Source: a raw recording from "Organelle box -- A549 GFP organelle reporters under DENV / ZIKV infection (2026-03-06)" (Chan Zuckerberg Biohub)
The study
Live A549 human lung adenocarcinoma cells, each well carrying one GFP-tagged organelle marker, were imaged in 3D every 6 h on a spinning-disk confocal under Dengue virus, Zika virus or no infection (two uninfected wells).

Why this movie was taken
It is one field of many in a systematic collection of organelle markers under infection, not chosen for what it shows. This well (D4) received Zika virus; dose is not given, and filming began an unspecified few hours after virus was added. Left: GFP-tagged ATG101, a marker for autophagosome formation sites, as a maximum projection that may not span the cells' whole depth (reduced in size, gamma 0.7, fixed contrast; brightest parts can saturate). Right: label-free phase, one plane. No channel reports which cells are infected. Four frames, at 0, 6, 12 and 18 h after the first frame; 0.353 µm per pixel. Cells can move, divide or detach unseen between frames. Bleaching, drift and focus are uncorrected. Comparison fields share marker and settings; fields of one well may overlap and are not independent replicates.

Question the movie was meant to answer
Do the distribution and brightness of ATG101-GFP, and the cells' shape and number, change over 18 h in a Zika-virus-treated well, and does any change differ from uninfected or Dengue-virus wells?

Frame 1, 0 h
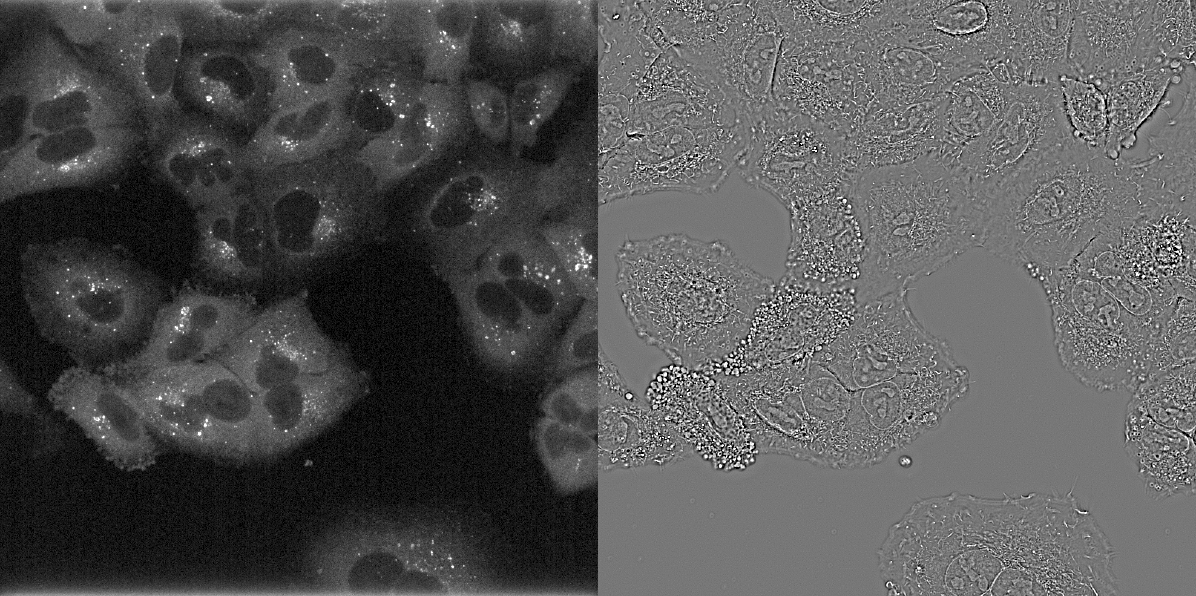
These A549 lung epithelial cells carry GFP on ATG101, which partners with ATG13 in the ULK1 kinase complex, together with FIP200. In fed cells, mTORC1 restrains this complex and much of it stays in the cytosol. When autophagy is induced, it gathers on ER-associated membranes to start autophagosomes, usually as small, short-lived puncta. Zika virus remodels the same ER for replication. In fetal neural stem cells its NS4A and NS4B proteins suppress Akt-mTOR signalling and promote autophagy, although other neural cells showed the opposite, mTOR activation with less autophagy [PMC8538649]. The experiment asks whether ATG101 redistributes as infection proceeds.

At this point most of the ATG101 is diffuse in the cytoplasm and largely absent from nuclei, at levels that differ between cells. Nearly every cell also holds bright puncta, mostly clustered beside the nucleus with a few farther out. The small ones may be initiation sites; the larger clumps could instead be ATG101 on or in endolysosomes, or autofluorescent lysosomes. One image cannot show autophagic flux.

Most cells are flat and attached, in islands with open space between them. Several have two or more nuclei or lobed ones, and a few in the lower island are crowded with refractile granules or surface blebs. Uninfected wells contain equally beaded, multinucleate cells, so these are ordinary features of this line in culture and identify neither stress nor infection.

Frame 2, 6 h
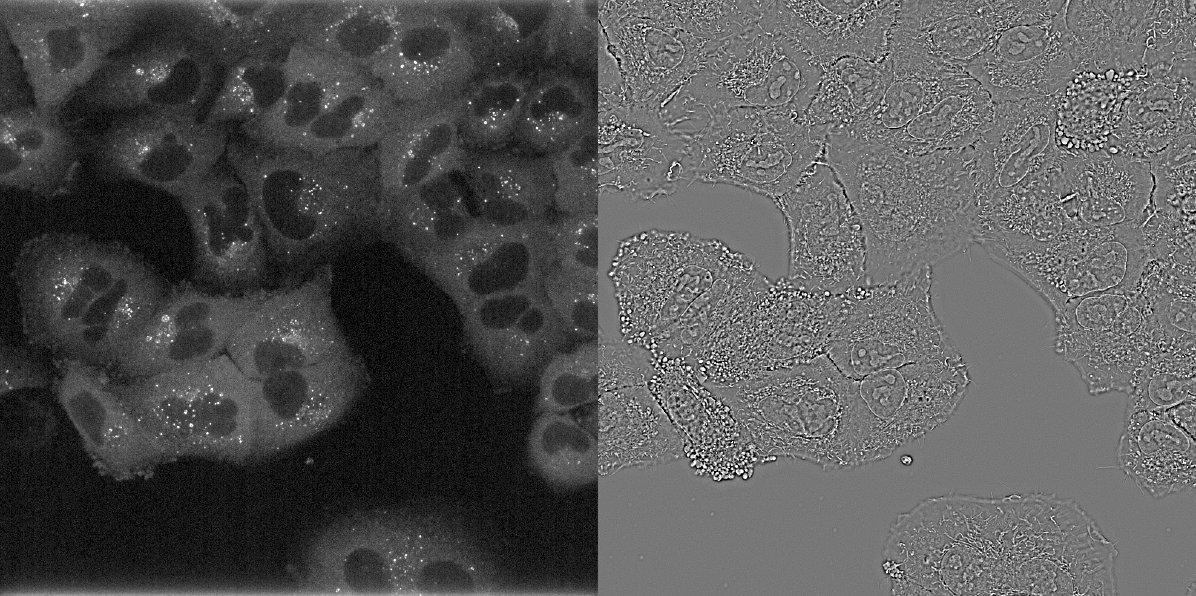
Over these 6 h ATG101 shows no field-wide redistribution: puncta hold about the same small share of the signal as before, roughly 3%, and still gather beside nuclei, so neither a surge of autophagosome initiation nor its suppression is evident. In the binucleate cell of the lower island, some larger bodies now stand apart as rings about 2-3 µm across. A rim of ATG101 fits a vesicle membrane, perhaps endolysosomal or autophagic, better than a small initiation site; one clump in this cell already had a hollow centre at 0 h.

Its left neighbour, which showed one nucleus before, now holds two elongated, lobed nuclear groups side by side with puncta on their outer flanks. It probably went through mitosis unseen, with cytokinesis incomplete or the boundary unresolved; nuclear reshaping is possible.

Beaded surfaces come and go: the cell linking the islands looks smoother, while one of the upper-right pair has become densely beaded. Such blebbing can accompany respreading after division. The heavily beaded lower cell stays attached, and there is no clear cell loss.

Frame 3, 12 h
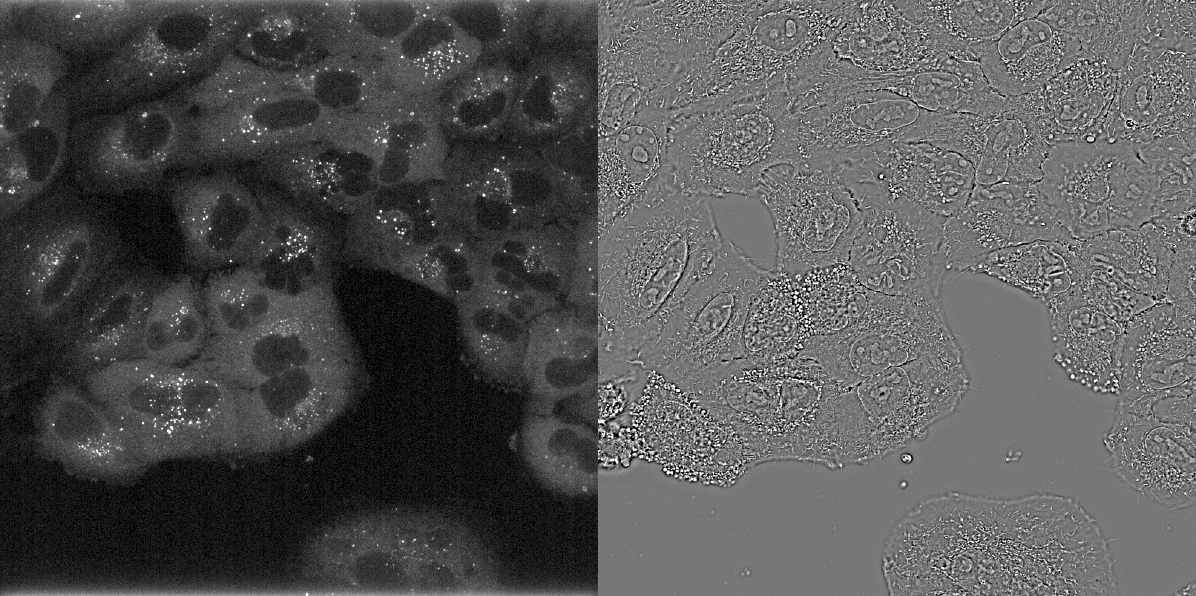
ATG101 has begun to shift into puncta across the field. Their share of the signal rises from about 3% to 4.6%, in both the upper sheet and the lower-left island, while the typical cytosolic level falls only slightly and the spots are no sharper than before. More initiation, slower turnover or added endolysosomal material would all fit. In the upper-right sheet the puncta also collect into compact patches pressed against concave or lobed nuclei: both cells of the upper-right pair now carry one. Zika gathers ER into such a juxtanuclear compartment in other cells, but nothing here reports virus.

The lower-left part of the sheet keeps growing. Where the left-hand cell held two nuclear groups at 6 h, two flat cells now lie side by side, each with one elongated nucleus and its own puncta, which supports division over nuclear reshaping. Their thin cytoplasm has nearly closed the gap between the islands, and their dimmer cytosolic ATG101 probably reflects thinning.

The ring-bearing binucleate cell is now small and compact, still with a ring among its puncta. A similar cell with a lobed nucleus sits beside it, and both are beaded; they may be sisters, but the division was not seen. The beaded upper-right cell has smoothed. Next to the lower beaded cell, where a flat, faintly expressing cell lay at 6 h, there are now rounded, blebbing bodies with almost no ATG101 signal; division or death could explain them.

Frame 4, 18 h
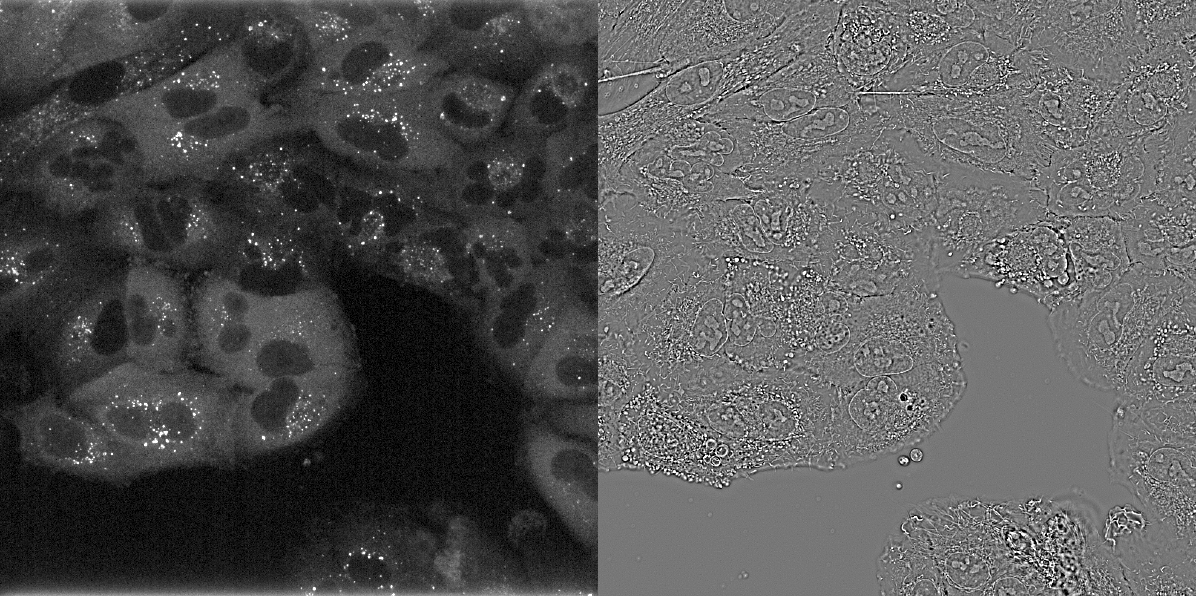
ATG101 is now concentrated in compact, round compartments, about 9-16 µm across, beside the nuclei of at least five cells in the upper-right sheet. Puncta fill or rim each one, the ATG101 between them is usually brighter than in the same cell's outer cytoplasm, and the nuclei bend into crescents or lobes around it; one compartment is a clear ring. Both cells of the upper-right pair built theirs gradually, from loose puncta at 6 h. In Zika-infected astrocytoma cells the ER condenses into just such a ring-shaped or round body that dents the nucleus [PMC8699624], so these cells are probably infected, although a large centrosomal cluster of endolysosomes could look similar. Across the field, puncta hold about 5% of the signal, against 3.4% at 0 h.

The isolated cell below the sheet is the clearest candidate for injury. Flat and evenly spread at 12 h, it now has a ragged outline and a thick, clumped region. Cytosolic ATG101 has fallen by about half outside that region, with bright puncta around a dark nucleus, and a faintly ATG101-positive blebbed body lies beside it. Early death with loss of cytosol would fit, though a dying neighbour could have drifted onto it.

Elsewhere, the gap between islands has closed. The cell beside it now shows two elongated nuclei with puncta on their outer flanks; it may have divided, but its nucleus was already lobed at 0 h. The heavily beaded lower cell is flatter, and the compact pair has spread, one cell still holding a fainter ring-like body.

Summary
ATG101 partners with ATG13 in the ULK1 complex, which starts autophagosomes on ER-associated membrane. Much of the complex stays cytosolic while mTORC1 restrains it. In this well most ATG101 stayed cytosolic and out of nuclei, but from 12 h a growing share moved into puncta: about 3% of the signal at 0 and 6 h, 4.6% at 12 h and 5% at 18 h. In the upper-right sheet, puncta and diffuse ATG101 gathered into round or ring-shaped compartments against bent or lobed nuclei, first as patches at 12 h and clearest at 18 h. Smaller rings, 2-3 µm across, in one lower-island cell are better explained by vesicle membranes than by initiation sites.

The sheet kept growing. A left-hand cell with two nuclear groups at 6 h had become two flat cells by 12 h, and spreading closed the gap between the islands. Beaded surfaces came and went, and uninfected cells bead just as much. At 18 h the isolated lower cell looked injured, with a ragged outline and about half its cytosolic ATG101 lost outside a thick, clumped region.

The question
The answer is a partial yes. ATG101 became more punctate over 18 h while median cytosolic brightness fell only about 10%. Among the fields compared, the share of signal in puncta rose from 3.4 to 5.1% here, from 3.8 to 6.6% in a second field of this Zika well and from 3.9 to 5.1% in one Dengue field. Three fields from two uninfected wells showed no comparable rise (3.5 to 3.3%, 4.3 to 4.0%, 3.3 to 4.2%). That favours an effect of infection, but with one well per virus it could be a well difference. Cytosolic brightness fell by a similar amount in uninfected fields, so that decline is not viral. Cells spread and filled space in every condition. One division is well supported, and one cell is probably dying at 18 h. Nuclear shape could not be measured reliably, no channel shows which cells are infected, exact counts are unsafe at the field edges, and six-hourly images miss puncta turnover, so more puncta need not mean more autophagic flux.

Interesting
1. Compact compartments about 9-16 µm across, rich in ATG101, sit against crescent or lobed nuclei in at least five upper-right cells at 18 h. Zika condenses ER into a ring-shaped or round juxtanuclear body that bends the nucleus in astrocytoma cells [PMC8699624], and its replication vesicles cluster on one side of the nucleus in most infected A549 cells by 24 h [PMC13288479]. ATG101 may therefore be gathering in or around remodelled ER. Confidence is moderate: the patches developed over time and similar ones appear in the second Zika field, but an uninfected field also has a concave nucleus beside puncta. Staining for viral envelope protein, dsRNA, FIP200 and LAMP1 would test it.

2. Paired nuclei have puncta on their outer flanks, at 6 h in a cell later seen as two and again at 18 h. An uninfected cell shows the same arrangement, so it is not viral. Daughters may inherit autophagic or endolysosomal bodies at opposite poles. Faster imaging with lysosome and centrosome markers would test it.

3. Round, sharply outlined bodies appear in phase at 18 h in the lower island: a group about 3-5 µm across by the beaded cell and two smaller dark ones beside a nucleus. The larger ones have no ATG101 rim. They could be vacuoles, which Zika induces from ER in some cells [PMC6971992], or lipid droplets or engulfed debris. Confidence is low. ER, lipid and LAMP1 labels plus viral staining would separate these.

